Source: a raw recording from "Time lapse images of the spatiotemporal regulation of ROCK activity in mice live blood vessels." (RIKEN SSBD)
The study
Subcutaneous arterioles of living mice were imaged by two-photon microscopy before and after focal laser ablation, using FRET biosensors for ROCK, ERK or PKA, or the calcium sensor R-GECO1.

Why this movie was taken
It is one of several calcium recordings around ablation, not selected for its content. R-GECO1 and hyBRET-ERK are switched on in smooth muscle (Tagln-Cre); no drug is listed. Top: magenta, R-GECO1 (elsewhere possibly tdKeima or autofluorescence); green, reference (hyBRET-ERK plus collagen-like fibres). Channel identities are inferred. Bottom: magenta/green ratio relative to baseline, blue 0.5, cyan 1, green 1.5, yellow 2, red 2.5; higher means more calcium; dimmed where signal is weak. Unreliable in burned tissue and flowing blood; small shifts may reflect focus. One optical plane, 179 x 89 µm, 0.349 µm/pixel; 142 frames, 1.13 s apart, 0-159 s. Frames 1-25 are baseline; 26-42 are black (no images), with ablation inferred in this gap; imaging resumes at frame 43 (47 s). Saved target, presumably the ablation site: 51% across, 70% down each panel. Two-frame means, smoothed, no motion or focus correction.

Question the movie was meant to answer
Do the smooth-muscle calcium signal and the vessel's shape differ before and after ablation, and if so where and for how long?

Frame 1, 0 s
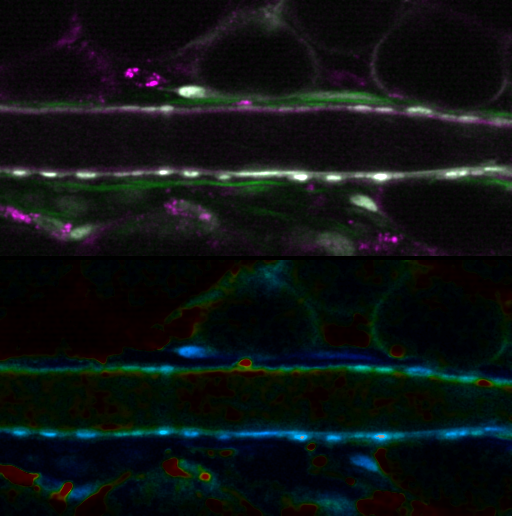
This is a subcutaneous arteriole in a living mouse, cut lengthwise so that its blood-filled lumen lies between two thin walls. Smooth muscle cells wrap around such vessels, so this plane cuts them crosswise, and the beads along each wall are probably these cell profiles, brightest where they are thick or contain the nucleus. Collagen-like fibres form a sleeve outside, and the large dark rounded spaces are probably fat cells. Some labelled cell bodies sit off the wall; the nearby granular cells may be autofluorescent macrophages.

In arterioles generally, calcium entry or release activates myosin light-chain kinase through calmodulin, and the muscle shortens and narrows the lumen; ROCK sustains force by restraining myosin phosphatase. Ablation, apparently aimed at or just outside the lower wall near mid-length, will test whether injury raises muscle calcium, how far that spreads, and whether constriction follows.

For now the vessel looks intact and open, about 22 µm between walls along most of its length and slightly narrower at one end. The R-GECO1 ratio in the muscle is mostly near or below the reference level, with no focal calcium rise. The high-ratio patches are mainly granular cells or weak-signal areas, so they are poor calcium evidence. One frame cannot establish resting tone.

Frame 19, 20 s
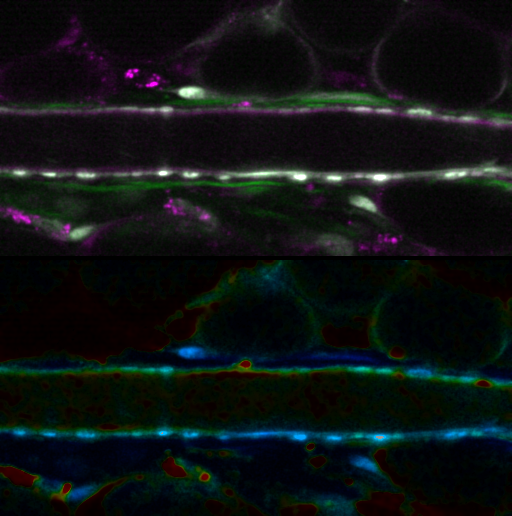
The arteriole holds steady through these 20 s of baseline. Its walls stay about 22 µm apart along most of the length, and neither wall constricts or dilates beyond frame-to-frame jitter. The R-GECO1 ratio also stays flat: no muscle cell flashes, and no calcium wave runs along or around the wall, including near the planned ablation site.

A steady width means the muscle's pull and the blood pressure are probably in balance. That need not mean the muscle is relaxed, because arterioles in general can hold tone with constant, modest calcium plus ROCK activity. Slow vasomotion could also have a period too long to show here, and averaging would blur very brief calcium events.

The bead-like profiles keep a lower ratio than the thin wall between them throughout, so this probably reflects differences in reference signal or sensor distribution, not lower calcium. Each cell is therefore best compared with itself after injury.

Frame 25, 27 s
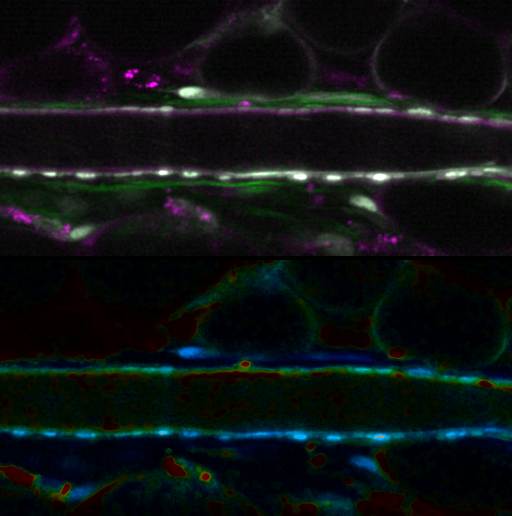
The arteriole is still at rest in this last image before the gap in which ablation is inferred. Both walls keep their spacing, and the R-GECO1 ratio along the muscle changes only by frame-to-frame flicker, with no flash or travelling wave. The 27 s baseline therefore gives no sign of a constriction or calcium rise already under way, though it cannot exclude slower vasomotion.

Blood is probably flowing fast through the open lumen: faint, short oblique streaks cross it in several baseline frames, as expected of cells smeared by scanning, and no compact cell outline is caught.

Both walls carry a thin, steady, higher-ratio rim on their lumen side. Because it faces inward on both sides, a simple sideways offset between channels is unlikely. It may be autofluorescent inner wall (endothelium or elastic lamina) or muscle with little reference signal, so it should not be read as high calcium.

A few of the brightest lower-wall beads have a tiny core where the signal is saturated and no ratio can be read; it is not a calcium hot spot.

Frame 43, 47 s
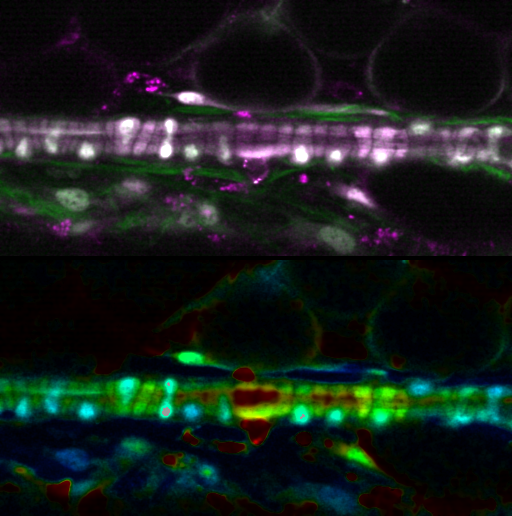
The arteriole has reacted to injury: its muscle calcium is up and the vessel is narrower, though the ~20 s gap hides which came first. A new ring-shaped, granular lesion lies at the target just outside the lower wall. The R-GECO1 ratio is highest in the muscle beside it and falls off toward both ends, with a sharp drop about 50 µm along on one side, which suggests cell-by-cell variation. Several lower-wall beads and two off-wall cells have risen above their own earlier ratios, so a new view of the wall cannot explain everything. Entry through damaged membrane, released ATP or gap-junction coupling could each contribute.

The open lumen is replaced by crosswise muscle bands, and the vessel is about 15 µm across. Recognisable beads have moved inward and rounded, and the fibre sleeve has followed, which favours active constriction. However, newly visible nuclei show that the plane also shifted, probably grazing the wall, so neither closure nor exact diameter is established.

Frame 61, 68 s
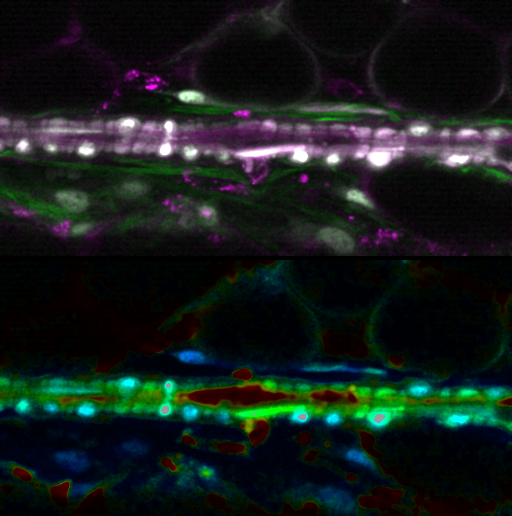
The injury calcium signal is decaying, though not everywhere at once, and the arteriole stays narrow. Three off-wall sensor-expressing cells recover first: one beyond the far wall drops from about 1.3 to below 1 by 51-53 s, a fainter one reaches its baseline by about 55 s, and the one near the lesion falls from about 1.5 to below 1 by 55-58 s. They keep their form, so pumping of calcium out or back into stores explains this better than focus. Wall muscle beside the lesion and in the neighbouring high-ratio block falls more slowly, toward about 1.5 and 1.4.

Muscle toward both ends, lowest at 47 s, instead gains another 0.1 or so and peaks at about 52-60 s. That fits a signal spreading along the wall, perhaps through gap junctions, though a plane shift could contribute. At one end the fibre sleeve is also pulled in about 1 µm further and eases back by about 70 s, suggesting brief extra contraction.

The vessel remains about 14-15 µm across; persistent calcium or ROCK could hold it. As the crosswise bands fade, a narrow central strip lengthens both ways from the lesion, probably a slit-like lumen re-entering the plane. Its extreme ratio reflects weak reference signal.

The bright lengthwise streak on the lesion-side wall lies where a long bright profile already ran before injury, so it is probably the same cell or cells.

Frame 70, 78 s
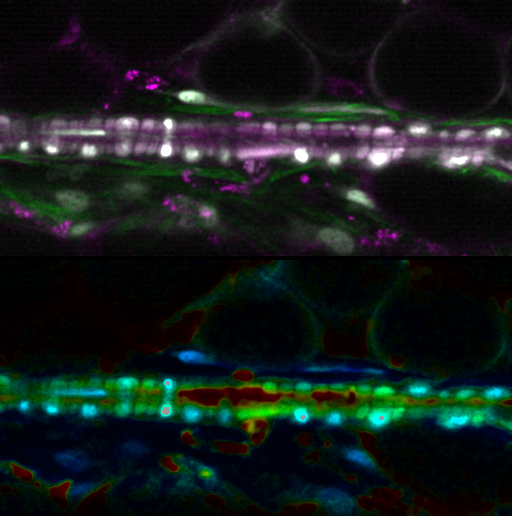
The arteriole holds its injury response: the outer wall stays about 14-15 µm across, with no progressive constriction or clear relaxation. The muscle is therefore still shortened, about half a minute after imaging resumed. The R-GECO1 ratio remains near 1.5 in the wall beside the lesion, while much of the wall farther away sits nearer 1. Any further decay is modest, because the ratio in the neighbouring high-ratio block dips slightly around 70 s and partly rebounds. At that dip the crosswise bands return and the central strip shortens together, without a matching width change, so a brief shift in plane is likelier than a calcium or lumen event. The recovered off-wall cells stay low, so there is no second calcium wave in them.

The bright streak by the lesion also dims and broadens at 70 s and again at 78 s, without losing its ratio of about 1.5, so its fading is not proof of sensor leakage or cell death. A second lengthwise streak, far from the lesion and low in ratio, becomes sharper; neither orientation fits circular muscle, so both might be endothelial-like cells carrying sensor.

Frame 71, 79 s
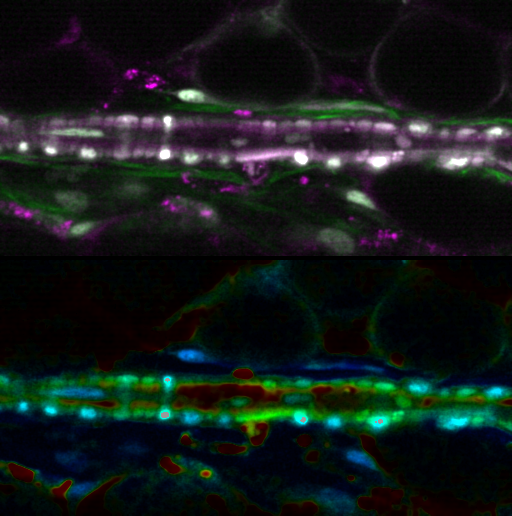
The arteriole now shows an open lumen between its walls, so the injury constriction has not closed it. Within about a second the crosswise bands vanish, the interior darkens, and facing muscle profiles move apart from roughly 9-10 to 11-12 µm, centre to centre, both beside the lesion and farther away. Muscle relaxing this fast and evenly is unlikely; the optical plane has probably moved nearer the vessel's midline, though a small pressure-driven widening could add to it. The outer width remains well below baseline, so constriction persists, but my earlier 14-15 µm probably overstated it.

Pale oval bodies, some with doubled outlines, now sit within the lumen. They are probably slow-moving or stuck blood cells: fast ones would smear into streaks, as they seemed to before injury, and a doubled outline fits one slow cell caught twice while images were averaged.

Muscle beside the lesion stays near 1.5 without a new flash, and the off-wall cells stay low. The lumen's high ratio is still weak signal, not calcium.

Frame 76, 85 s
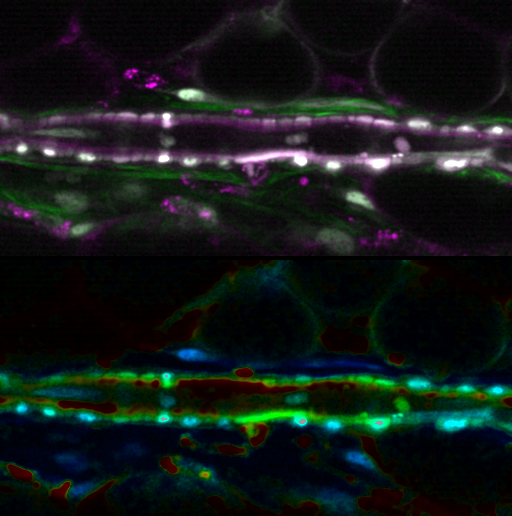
The arteriole is reopening, while the blood inside nearly stops and then turns back. Most of the pale ovals shift together along the lumen, so they are blood cells. Tagln (SM22α)-Cre recombined in about 28% of blood monocytes and neutrophils in other mice (PMC9263136), so they may be sensor-bearing leukocytes. They drift away from the narrower end of the vessel until about 81 s, hardly move at 81-83 s, then head back toward that end at roughly 5-10 µm/s by 85 s. Narrowing here or out of view has probably cut the driving pressure to almost nothing, with flow now restarting. One oval farther along barely moves and may be adhering to the wall.

The walls part in small steps over 6 s: a bright facing bead pair separates from about 11.5 to 13.7 µm, and other profiles by about 0.5-2 µm. Both walls move outward, favouring some true relaxation or pressure-driven distension. The fading lengthwise streak and crosswise bands show that the plane also shifted. R-GECO1 stays near 1.5 beside the lesion, so no clear calcium fall accompanies the widening; reduced calcium sensitivity is possible but untested.

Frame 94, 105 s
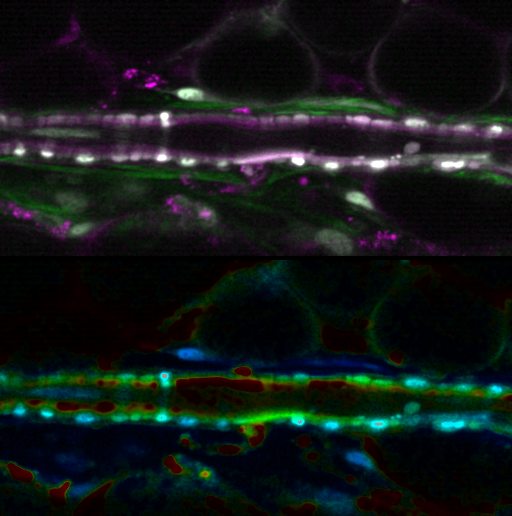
The arteriole's reopening slows sharply and becomes uneven. The facing bead pair stays near 13.5 µm, and a stretch about 45 µm beyond the lesion gains and then loses roughly 1 µm, while the walls beside the lesion and toward both ends part by another 1-2 µm. Muscle pull and pressure are therefore close to balance in some segments, at a diameter still well below baseline.

Blood flow probably speeds up again: the drifting ovals are gone by 88 s, and faint oblique streaks like those before injury cross the lumen instead.

Calcium keeps draining unevenly. The R-GECO1 ratio slips toward 1-1.2 in several muscle profiles farther along both walls, while the streak beside the lesion stays near 1.5. Lingering entry through injured membrane could explain this, though slight refocusing may contribute, as crosswise bands reappear toward one end.

The remaining oval turns and shifts about 3 µm, mostly by 93 s, then rests against the lesion-side wall until 105 s, supporting adhesion, probably of a leukocyte. Its own ratio falls from about 1.5 to near 1.1, roughly half of it while it turns and settles, possibly a fading calcium signal.

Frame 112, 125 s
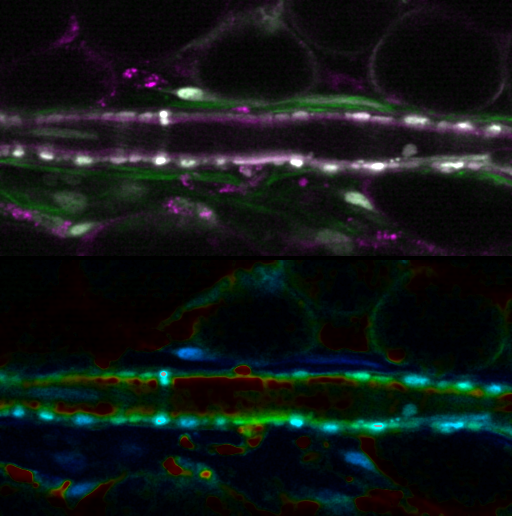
The arteriole is now relaxing along most of its length, including the segment that had paused. The facing bead pair parts from about 13.5 to 15 µm. Other profiles, both beside the lesion and farther along, separate by a similar 1-2 µm, gradually and mostly by about 118 s. Both walls move outward while the off-wall cells stay in place, which favours real widening, although the dimming of some deeper cells shows that focus changed slightly too. The vessel remains narrower than baseline.

R-GECO1 slips a little further toward 1 in several wall profiles, but the streak beside the lesion stays near 1.4-1.5. Blood pressure is probably stretching muscle whose force is fading; falling ROCK activity could contribute but is not measured here. The wall at the lesion moves outward with the rest, so injured muscle yields too despite its higher ratio, but it keeps its inward bow of just over 1 µm.

The adherent cell rides outward with its wall, without rolling away, which strengthens the case for attachment.

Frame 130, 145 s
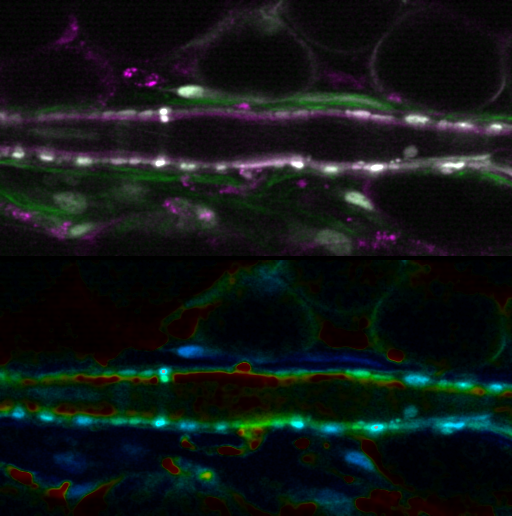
The arteriole keeps relaxing, slowly and unevenly. The facing bead pair parts from about 15 to 16.5 µm in small steps, without the jump expected from an abrupt refocus. Profiles near the lesion widen by about 1.5-2.5 µm, but those at the narrower far end barely separate. Both walls move outward, and the nearby cell beyond the far wall is nudged about half a micrometre with it, while off-wall cells on the lesion side stay put. Pressure is therefore probably distending muscle whose force is fading, but width remains below baseline.

R-GECO1 shows no new flash or clear further fall: most wall profiles stay near 1, and the lesion-side streak near 1.4. Widening without an obvious calcium drop fits slow force decay, perhaps from restored myosin phosphatase activity, which is not measured here.

The wall on one side of the streak yields more than the streak segment, about 2 against 1 µm, so the segment still bows inward by about 1.5 µm. It may be stiffer or still contracted. The adherent cell remains attached.

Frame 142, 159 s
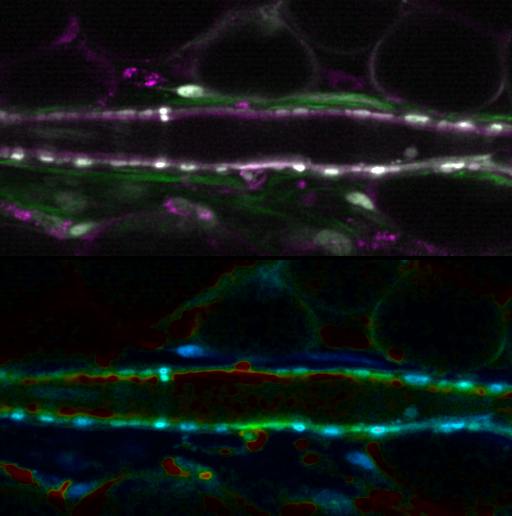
The arteriole is still recovering at the end of the recording, but it has not returned to its 22 µm baseline. The facing bead pair parts from about 16.5 to 17.5 µm. Profiles near the lesion widen by roughly 1 µm in small steps, while the narrower far end barely changes. The nearest off-wall cells hold their positions, so pressure is probably still distending muscle whose force is fading. Some fibres and one deeper cell dim, so slight refocusing may add to the apparent widening. Recovery is uneven: the middle of the vessel has regained about 75-90% of its baseline width, but both ends only about 65-75%, although calcium rose least there.

The streak segment moves outward by about half a micrometre and keeps its inward bow. Its R-GECO1 ratio has drifted down to about 1.35-1.4, still well above its own baseline of 0.8. Most other wall profiles stay near 1, close to but often slightly above baseline.

Overall, the muscle's calcium rise faded largely within a minute or so of imaging resuming, whereas the constriction outlasted it. That fits lasting calcium sensitisation, possibly through ROCK, but neither is tested here.

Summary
In this arteriole, circular smooth muscle sets the diameter: calcium activates myosin, the cells shorten, and blood pressure opposes them. From 0 to 27 s the walls stayed about 22 µm apart along most of the vessel and the R-GECO1 ratio was steady. When imaging resumed at 47 s, a lesion lay just outside one wall, muscle calcium was raised along much of the vessel, and the outer width was about 14-15 µm. The unrecorded gap hides which change came first. Off-wall cells recovered by about 53-60 s. Muscle beside the lesion fell more slowly, while muscle toward the ends rose a little further before falling, peaking at about 52-60 s. Most wall muscle was near 1 by 105 s, often still slightly above its own baseline.

The narrowing lasted longer. An open lumen was visible from 79 s, partly because the plane shifted. Blood cells inside it drifted one way, nearly stopped at 81-83 s, then turned back; by 88 s only faint streaks remained, so flow was probably fast again. The walls parted unevenly, most slowly around 88-105 s. By 159 s the middle of the vessel was about 17-20 µm wide and the ends about 13-16 µm. Lingering calcium, calcium sensitisation (possibly through ROCK) and slow force decay could each explain the lasting tone, but none was tested.

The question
Partly answered. Both calcium signal and shape differ after ablation: compare 0-27 s with 47 s. Calcium was highest around the lesion and in a neighbouring muscle block, and lower toward the ends. It fell mostly within a minute of resumed imaging, but the lesion-side streak was still about 1.35-1.4 at 159 s, against 0.8 before, and many muscle profiles remained slightly raised. Narrowing extended along the whole visible segment and persisted at 159 s, most strongly toward the low-ratio ends (about 65-75% of baseline width, against 75-90% in the middle), so its full duration is unknown. The lesion-side wall also kept an inward bow of about 1.4 µm.

The frames at 47, 79, 105 and 159 s show this sequence. Onset and peak are missing, and focus shifts blur the early diameter. Three companion recordings also show a raised ratio and a narrowed vessel when imaging resumes, but none of these lacked ablation, so laser injury remains the likely, not proven, cause.

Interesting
1. Off-wall sensor-bearing cells were raised at 47 s and recovered before the wall muscle. They may be pericyte- or fibroblast-like (Tagln-Cre also recombined in resting heart fibroblasts in other mice, PMC9263136), sensing a diffusible signal such as ATP and clearing calcium faster. The rise is fairly certain; identity and signal are guesses. Test with cell markers and purinergic blockers.

2. The lengthwise streak by the lesion fell from about 1.7 to 1.5 within 15 s, then only to about 1.35-1.4, even as its wall moved outward. A long bright profile already lay there before injury. It may be an injured muscle cell or a sensor-bearing endothelial-like cell; the broader high-ratio rim opposite may be folded, autofluorescent inner wall. Persistence is fairly certain, meaning is not. Test with endothelial labelling, a membrane-damage dye and sensor-negative mice.

3. A sensor-bearing cell turned and settled on the lesion-side wall as flow picked up, by about 93 s, and stayed to the end. Its ratio fell from about 1.5 to 1.25 while settling, then slowly to about 1. It may be an adherent leukocyte whose activation signal was fading. Attachment is likely; identity and calcium change are uncertain. Test with leukocyte labels, adhesion-blocking antibodies and volume imaging.

